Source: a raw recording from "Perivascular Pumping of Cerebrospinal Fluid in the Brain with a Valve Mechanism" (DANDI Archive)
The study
The authors image penetrating branches of the middle cerebral artery by two-photon microscopy in living mice, at two depths (0 and 100 µm), while air puffs stimulate the whiskers. They ask how arterial wall motion could move cerebrospinal fluid along the spaces around these vessels.

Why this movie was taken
It is one of many similar recordings, made to study the blood-flow response to neural activity; it was not chosen for what it shows and may be uneventful. Male C57BL/6JRj mouse 305, 99 days old, recording 3, at 0 µm, the upper plane. FITC dye in the blood makes vessel lumens bright, so lumen width reports vessel diameter; the fluid around the vessels is not labelled. One grayscale panel: the round profile near the centre is the penetrating artery in cross-section, with other vessels around it. Baseline 0 to 30 s, air puffs 30 to 60 s (protocol timing), no stimulus 60 to 97 s. The 175 frames each average 33 raw frames (about 0.6 s), so heartbeat pulsation is not resolved. Contrast is fixed (gamma 0.8); motion and bleaching are not corrected. Comb-like edges are a scan artefact. Scale not recorded; the picture may be rotated or mirrored.

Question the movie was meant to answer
Does the artery's diameter change around the whisker stimulation, and if so, when and how?

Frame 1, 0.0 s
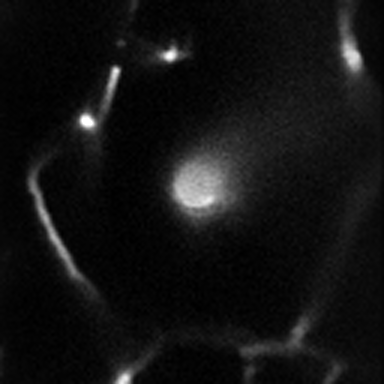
A penetrating artery carries blood from the middle cerebral artery's surface branches down into the cortex, and its smooth muscle sets how much flow reaches the capillaries below. Endothelium lines the lumen, rings of contractile muscle surround it, and a fluid-filled space and astrocyte endfeet lie outside; only the FITC-filled lumen is visible here. At rest, pressure and calcium-driven contraction hold the muscle partly constricted. In other work, active neurons and their partners release signals such as potassium, nitric oxide and prostaglandins, which relax that muscle within seconds. The whisker puffs at 30 s test whether this artery dilates, and so whether its wall could push on the surrounding fluid.

For now the mouse is in the unstimulated baseline. The artery is open and perfused, its lumen a nearly round, dye-filled disc, as expected when it is cut across its axis. The faint haze stretching from one side is probably the out-of-focus segment linking it to the surface. Thin vessels, probably capillaries and small venules, run around it at a distance, leaving a zone without visible vessels like the capillary-poor sleeve known around cortical arteries. A single frame gives the starting calibre but cannot show whether tone is steady or already fluctuating.

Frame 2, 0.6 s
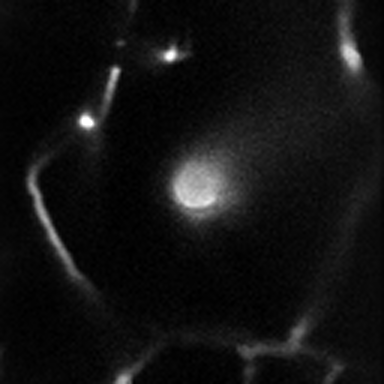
The artery holds its calibre over this first 0.6 s of baseline: its dye-filled lumen keeps the same width and round outline, so the muscle ring shows no visible net contraction or relaxation. That is expected over so short an interval without puffs, since tone usually drifts over several seconds, and it does not rule out slower spontaneous oscillations.

The lumen is brighter along one edge than in its middle, in both frames. FITC stays in the plasma and red cells exclude it, so this crescent may be a cell-poor plasma layer that flowing blood leaves along the wall, although a slight tilt of the vessel could look similar. The thin vessel facing the artery changes only marginally in position and sharpness, more likely from small tissue movement than from any change in its own diameter.

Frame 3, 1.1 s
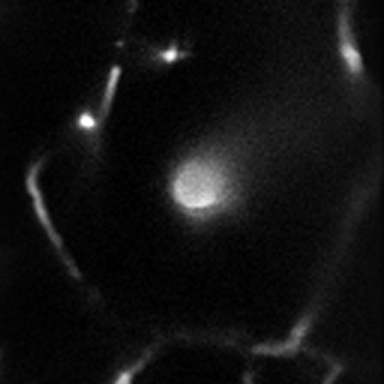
The artery keeps its tone: its lumen has the same width and round outline, so the smooth muscle shows no net movement about one second into baseline. The brighter crescent along one edge persists for a third frame, so it is a stable feature of this cross-section, though that fits vessel tilt as well as a plasma layer.

The thin vessels change more, and the change looks like blood content and not depth. The probable capillary facing the artery breaks into dark bands with plasma between them along its far stretch, while the stretch near its bend stays bright. Capillaries carry red cells in single file, and these exclude FITC, so a denser group of cells is probably crossing the far stretch; a depth shift should dim the vessel more evenly. At the junction beyond the artery, a short dark gap also appears where a side branch leaves, while the adjoining stem keeps its signal. Cells entering or lodging at that branch could cause this. Neither reading requires capillary constriction.

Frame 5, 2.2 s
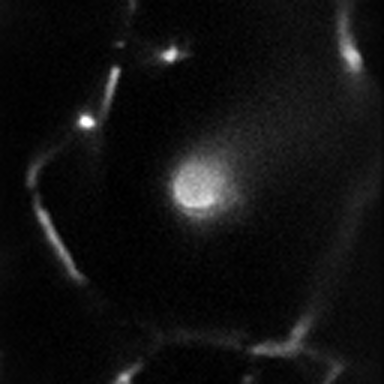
The artery still holds its resting tone: its lumen keeps essentially the same outline to 2.2 s, and the slightly fuller look on the haze side lies within a blurred border, so it is not evidence that the muscle relaxed. The bright crescent along one edge persists.

Blood in the capillary facing the artery is moving slowly, from the bend toward its far end. The dark band that crossed the far stretch at 1.1 s has moved on, leaving bright plasma behind it. A second dark band enters at the bend by 1.7 s and lies just past it at 2.2 s, having advanced about half the artery's width in 0.6 s. Cells this slow stay distinct in averaged frames, so the bands are probably groups of red cells, or a white cell with red cells behind it. A faint segment linking the bend toward the neighbouring bright profile also appears. At the junction beyond the artery, the side branch loses about a quarter of its signal while the adjoining stem gains about a fifth. These opposite changes suggest that cells are filling the branch while plasma collects in the stem, and do not fit a simple shift in depth.

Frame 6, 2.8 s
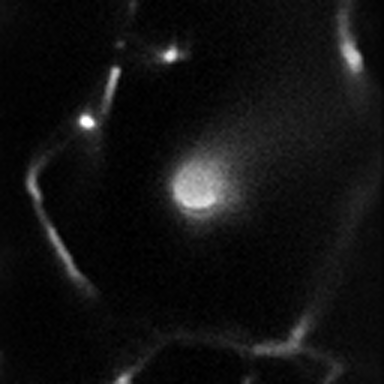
The artery keeps its resting tone: its sharp lumen edge stays where it was, and the slightly fuller look on the haze side at 2.2 s has receded, so that was flicker at a blurred border and not muscle relaxation. The bright crescent remains.

The capillary facing the artery is still perfused, and its cells keep travelling away from the bend. Plasma signal has refilled the stretch just past the bend, while the dark band now lies about half an artery width farther along, the same step it took between 1.7 and 2.2 s. Two equal steps in one direction support slow flow, near one artery width per second, and argue against a lasting plug. The far end has brightened too, as the earlier band cleared it. The link from the bend to the neighbouring bright profile has faded slightly. At the junction beyond the artery, the side branch dims further while the stem stays bright, so blood there is probably slowing or stopping as the facing capillary flows.

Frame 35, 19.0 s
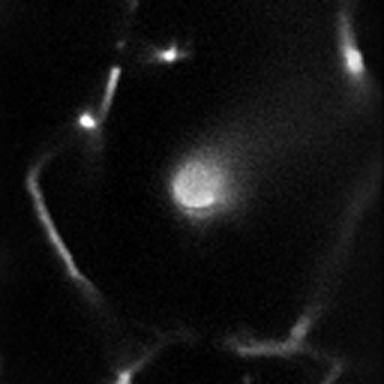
The artery is still holding its resting tone at 19.0 s, about 11 s before the puffs: its lumen keeps its round outline and bright edge crescent, and its width has varied by only about 1 to 2% since 2.8 s. Contraction in the smooth muscle ring and blood pressure therefore seem balanced, and any spontaneous vasomotion, often near 0.1 Hz in other mouse work, is weak here. The haze beside the artery varies without the sharp wall moving.

The capillary facing the artery carried its dark band on to the far end by 4.5 s and has since been filled past its bend, so whatever excluded dye there passed through and did not lodge.

Beyond the artery, flow at the branching vessels has probably stopped. The stem stays bright as a standing plasma column, the side branch stays dark, and the boundaries between them hold still for seconds at a time. Near 16 to 17 s the end of the column slides along the connecting branch and stops again, leaving a dark gap in its middle. Moving blood would blur such boundaries, so halted cells fit better than altered depth or constriction.

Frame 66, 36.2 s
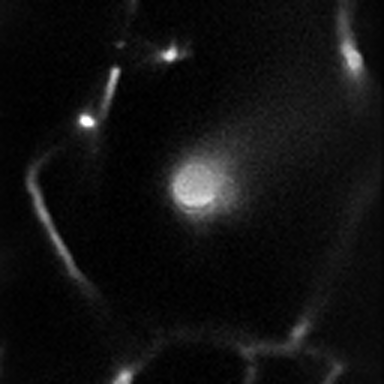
About six seconds into the puffs, the artery shows no clear dilation yet. Its lumen lay about 2% below its early-baseline width from roughly 24 to 35 s, and by 36.2 s it is about 1% wider, with a fuller blurred side; this is within its resting variation. In other awake mice the response to air puffs peaks within about 5 s [PMC9780254], so any response here is late or small.

The capillary network changed before the puffs. At 26.8 s the branching vessels beyond the artery restart abruptly: the standing plasma column vanishes and the dark side branch and connecting branch refill. By 27.9 to 29.5 s dark bands in the capillary facing the artery run toward its bend, opposite to their direction in the first seconds. Its mean plasma signal falls by nearly half, so it now carries more cells. The freed branches have probably changed the pressure across this capillary and reversed its flow. Because this began before 30 s, the puffs did not start it.

From 34.6 to 35.7 s the capillary stalls, with two sharp-edged dark gaps fixed between plasma segments; by 36.2 s flow has resumed.

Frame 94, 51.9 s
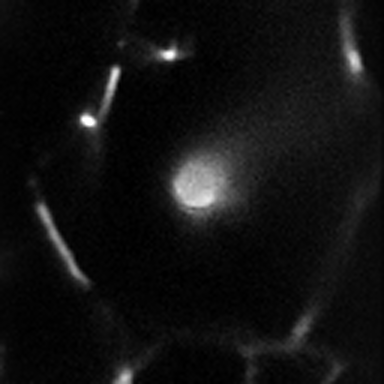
Between 36.2 and 51.9 s the artery widens slightly and then returns. From 36.8 s, nearly 7 s into the puffs, its lumen is about 4% wider than in the last 10 s of baseline, with the edges on opposite sides of the haze axis both moving outward while the crescent edge stays put. It remains about 3% wider until 44 s and is back by about 48 s, while puffs continue. Brief smooth muscle relaxation is the likeliest cause, because distant haze and vessels do not brighten in step. But the artery was 2 to 3% wider early in baseline too, so the peak exceeds its earlier resting width by under 2%, and a spontaneous fluctuation is possible. At 51.9 s no widening remains.

The capillary facing the artery stalls again from 39.0 to 43.5 s, with fixed sharp-ended plasma segments, then flows. Dark bands cross it toward the bend at 45.7 to 47.9 s and 49.6 to 51.3 s. At 51.9 s the last one has reached the bend and slowed, leaving the bend dark and a sharp-ended plasma column behind it. Halted red or white cells explain these ends better than constriction.

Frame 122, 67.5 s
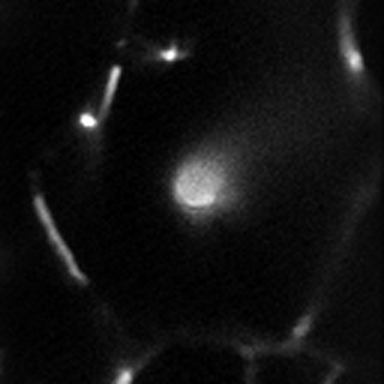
About 7.5 s after the puffs end, the artery still carries close to its resting tone. Its sharp lumen edge and bright crescent have barely moved since 51.9 s, and its width has eased down by about 2%, gradually and without a step at the end of the puffs. The smooth muscle therefore shows no late dilation. A small constriction below baseline, which sometimes follows stimulation in other work, cannot be told from slow drift of the tissue. With so little wall movement visible, there is no sign here of a large push on the surrounding fluid.

The capillary facing the artery has stopped. Since about 52 s its bend has stayed dark, crossed by faint bands, and the plasma column behind it keeps both sharp ends, creeping only slightly away from the bend. Such fixed boundaries would blur if blood were flowing, and the column is brighter than when cells were streaming through it. Probably red cells, perhaps behind a white cell, are packed at the bend and the column is plasma trapped upstream. In other mice most stalls last under 8 s [PMC10495839], so this one is long. Nearby branches stay filled.

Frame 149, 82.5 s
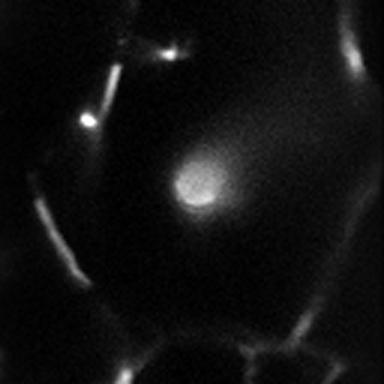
The artery is still near its resting tone 22.5 s after the puffs end. Its width is about 1 to 2% less than at 67.5 s, the bright-crescent edge having crept inward while nearby vessels also shifted slightly, so slow drift in depth or tilt is as likely as added contraction. There is no delayed dilation, and no sign that the wall is displacing much of the surrounding fluid.

The capillary facing the artery remains stalled, but its halted contents rock. Near 74 s the faint bands at the dark bend and both ends of the trapped plasma column slide together about a third of an artery width away from the bend. They jostle there for some six seconds, then slide back between 79.7 and 80.8 s and stop. Neighbouring vessels shift less than a tenth as far, so the blood has moved inside a nearly still vessel. Slight brightening of other vessels at the same time hints at a small movement of the brain, and a passing change in pressure across the blocked capillary may have pushed the column to and fro. It did not clear the plug.

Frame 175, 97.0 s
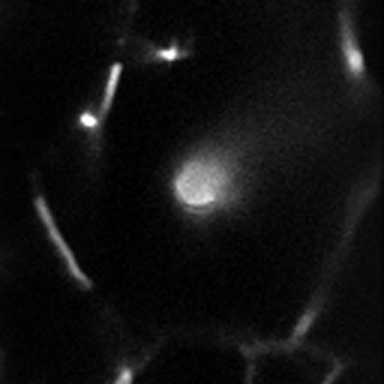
The artery ends the recording near its resting tone, 37 s after the puffs stop. Its width is unchanged since 82.5 s and about 3% below that at the end of baseline, a difference that crept in gradually. The blurred side looks a little fuller while the haze along the crescent edge thins, so a slight change in tilt or depth fits at least as well as muscle contraction.

Over the whole recording, this artery shows only a small, brief widening early in the puffs and no clear undershoot, so wall movement here gives no evidence of strong displacement of the surrounding fluid. Weak local neural activation, or a response confined to other branches or depths, could explain this. Heartbeat pulsation remains untested.

The capillary facing the artery is still stalled. Its bend stays dark and its trapped plasma column keeps the same sharp ends from 94.2 to 97.0 s, about 45 s after it stopped. The branches beyond the artery keep their plasma signal, so the block seems local. In other work even brief stalls quickly lower oxygen inside a capillary [PMC12340613]; this movie does not report oxygen.

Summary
A penetrating artery delivers blood to cortical capillaries, and its smooth muscle sets the flow by changing calibre. This artery's dye-filled lumen changed little. It varied by 1 to 3% in baseline, widened by about 4% from 36.8 s, nearly 7 s into the puffs, returned by about 48 s, and ended about 3% below its late-baseline width after a slow decline that may be tissue drift.

The capillaries changed far more. Branching vessels beyond the artery stood nearly still from about 2 s and restarted abruptly at 26.8 s. In the capillary facing the artery, dark bands of cells moved away from the bend at 1.1 to 4.5 s, but toward it from 28 s onward. This capillary then halted at 34.6 to 35.7 s and 39.0 to 43.5 s, and from about 52 s to the end. During the last halt its bend stayed dark and a sharp-ended column of plasma sat trapped beside it.

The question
The movie answers this with a small, uncertain yes. Relative to the last 10 s of baseline, the artery was about 4% wider at 36.8 to 39 s and about 3% wider until 44 s, with opposite edges moving outward. This was the largest quick change in the recording. However, it exceeds the width in the first 20 s by less than 2%, came later than the roughly 5 s peak reported in awake mice [PMC9780254], and is one trial; single responses in other work are often no larger than resting fluctuations [PMC8270975]. Another recording of this mouse at this plane shows no such step, and one at 100 µm shows a similar rise near 84 s without puffs. By contrast, arteries in two other mice of the same set widened by 11 to 13% within 5 to 7 s. There is no large or sustained dilation and no clear undershoot, because slow drift hides changes of a few per cent. The movie gives no sign of strong wall-driven fluid displacement; the fluid itself is unlabelled. Averaging repeated trials, with depth tracked, would settle it.

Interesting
1. Flow in the facing capillary probably reversed when the branches beyond the artery restarted. The restart at 26.8 s preceded the first bands moving toward the bend by about 1 s, and the capillary's plasma signal fell by nearly half, as if it now drew more cells. Confidence in the two opposite directions is high; that the restart caused the reversal is a guess, since the connection between these vessels is not visible. Simulated single-capillary blocks do reverse flow in neighbours [PMC8421069]. Both events preceded the puffs. Line scans in all the branches together would test it.

2. The facing capillary stalled for at least 45 s. Its dark stretch is about as long as the artery is wide, suggesting stacked red cells, perhaps behind a white cell. Confidence is high for the stall and low for the cell type; a white-cell label would show it. Repeated trials with no-puff controls would test any link to the puffs.

3. The halted contents rocked. From about 74 to 80.5 s the faint bands and both ends of the plasma column moved together by about a third of an artery width, then returned, while neighbouring vessels shifted less than a tenth as far. Movement of blood within the capillary is likely; a passing pressure change is a guess. Recording body movement and blood pressure would help.

